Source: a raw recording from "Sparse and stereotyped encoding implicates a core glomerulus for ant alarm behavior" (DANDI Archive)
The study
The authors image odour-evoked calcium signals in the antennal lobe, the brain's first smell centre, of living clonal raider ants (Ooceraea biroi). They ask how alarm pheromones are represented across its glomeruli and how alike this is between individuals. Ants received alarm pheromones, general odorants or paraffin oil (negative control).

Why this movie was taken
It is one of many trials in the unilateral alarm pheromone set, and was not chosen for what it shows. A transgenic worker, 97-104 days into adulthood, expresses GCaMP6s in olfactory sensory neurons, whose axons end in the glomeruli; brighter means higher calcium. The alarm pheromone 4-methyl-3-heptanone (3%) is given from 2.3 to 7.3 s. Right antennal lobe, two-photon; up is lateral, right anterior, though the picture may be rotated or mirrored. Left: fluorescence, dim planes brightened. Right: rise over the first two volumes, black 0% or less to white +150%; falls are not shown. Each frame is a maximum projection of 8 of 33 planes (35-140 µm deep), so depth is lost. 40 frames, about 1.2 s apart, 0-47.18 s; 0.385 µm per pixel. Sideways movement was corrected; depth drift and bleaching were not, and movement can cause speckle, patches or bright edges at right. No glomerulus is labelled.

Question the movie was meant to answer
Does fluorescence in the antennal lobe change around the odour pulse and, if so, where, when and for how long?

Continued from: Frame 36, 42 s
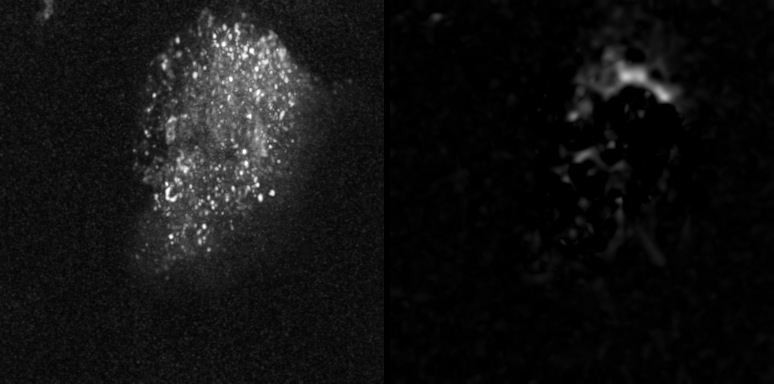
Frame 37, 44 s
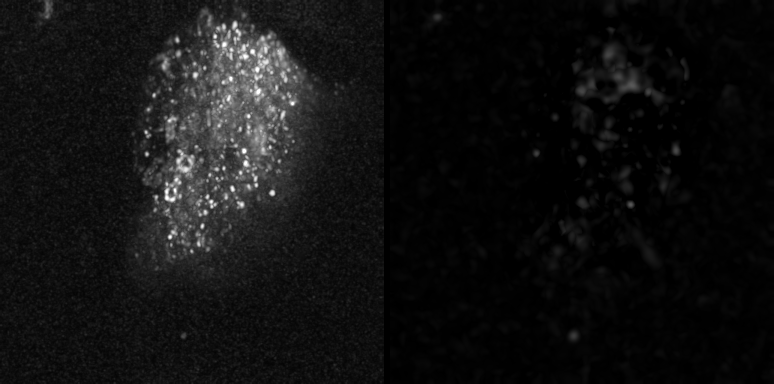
The lobe has probably slipped to another depth about 36 s after the pheromone ended, and its sensory terminals show no response tied to the odour. By 44 s the bright lateral arch has collapsed within one volume into a faint, mottled rise. A dim remnant lies near its brightest part, as fading calcium would leave, but the anterior limb is almost gone and weak patches appear further laterally. GCaMP6s clearing from terminals that fired together should dim the arch more evenly and more slowly, so the late spontaneous burst I left open at 42 s looks less likely.

Raw fluorescence shows the displacement: both posterior ring-like profiles regain dark centres, medial grains sharpen and one of the two anterior-medial edge grains vanishes. The lone spot beyond the medial tip also returns, in both raw signal and rise. Scattered grain-sized rises across the lobe fit displaced grains better than glomeruli filling with calcium.

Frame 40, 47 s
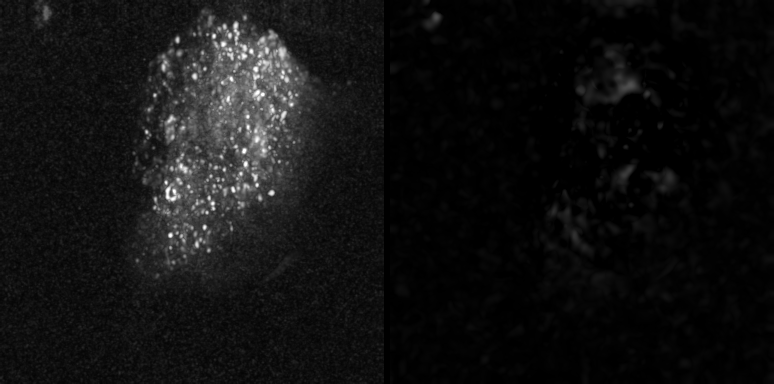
The sensory terminals end the recording with no rise that can be tied to the pheromone, now about 40 s after it stopped, and the lobe is probably still switching between depths. In raw fluorescence the streak outside the lobe appears at 45 s, vanishes at 46 s and returns by 47 s; the spot beyond the medial tip is gone at 45 s, only faintly back in the rise map at 46 s, and gone again at 47 s. By then one posterior ring-like profile is also lost, many grain-sized rises clear together and two anterior-medial patches flank a dark gap, as expected if labelled structures leave the sampled planes.

The lateral remnant weakens at 46 s and recovers by 47 s, so it no longer looks like the fading calcium I allowed at 44 s. A lasting depth offset or weak spontaneous firing could hold it. The patch at the medial end of the strongest resting cluster, the best candidate for a pheromone response, shows almost no rise now. Other small or brief odour responses may have been masked by movement.

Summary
Olfactory sensory neurons carry odour signals from the antenna into antennal lobe glomeruli, where spikes raise calcium in their terminals. GCaMP6s reports this input, not the lobe's output. At rest (0 s), labelled axons outlined a grainy neuropil with ring-like profiles. The clearest probable pheromone response was local: a patch about 9 µm across, at the medial end of the strongest resting cluster, gained raw fluorescence relative to the lobe from 5 s, with odour on, and stayed raised to about 16 s. Other patches on the anterior-medial margin at 5 s mostly went by 6 s and were probably movement. At 17 s, almost 10 s after the odour, a second event began. Haze through the posterior and medial neuropil lifted the lobe's raw fluorescence about 12% within two volumes, then faded until about 33 s. This was probably widespread calcium of unknown cause. A lateral arch at 42 s lasted one volume and was probably displacement. Raw structure and objects outside the lobe came and went throughout, so the brain was also shifting in depth.

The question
Yes, probably, but weakly and in one small place. The cluster-end patch rose during the pulse (5 s), held a plateau of roughly 10-15% above the rest of the lobe in raw signal from 7 to 16 s, and kept its place through depth shifts that made other structures vanish. In another 3% trial of this ant the same place brightened as the odour arrived and also outlasted the pulse, and a 48% trial brightened the same region. Such sparseness is expected: in younger clonal raider ants this odour drives a median of two to four of about 500 glomeruli (PMC11265976). Limits: the rise is small, movement is large, and no paraffin oil control was compared. The broad rise (17 to about 33 s) is the largest change, but it is too late for a direct response and does not recur in the ant's other 3% trial. The arch at 42 s is later still.

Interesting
1. The late broad rise filled the neuropil between the grains without brightening the grains, and survived repeated rearrangement of the tissue. Synchronised spontaneous firing, antennal movement or an unrecorded stimulus could cause it. Rise in fluorescence: sure; calcium: fairly sure; cause: a guess. Test: film the antennae and record long odour-free periods with a calcium-insensitive red marker.

2. The brain seems to switch between depths, because structures outside the lobe come and go as lobe contours change (clearest at 36-39 s). Muscle contraction or haemolymph pumping could drive this. Movement: fairly sure; cause: a guess. Test: image a red marker while filming the muscles.

3. The posterior-medial ring, roughly 5 by 7 µm, recurs in place from 0 to 47 s. It could be a small glomerulus innervated only around its shell, or axons surrounding a trachea or another process. Identity: unsure. Test: high-resolution stacks with synaptic and glial staining, plus an odour panel.

4. Fine bright grains persist throughout the lobe of this old worker. They may be axonal swellings, indicator aggregates or age-related autofluorescent granules; their steadiness during the broad rise favours inert material for many of them. Persistence: fairly sure; identity: unsure. Test: compare young and old workers with and without GCaMP, using emission spectra and lysosomal staining.

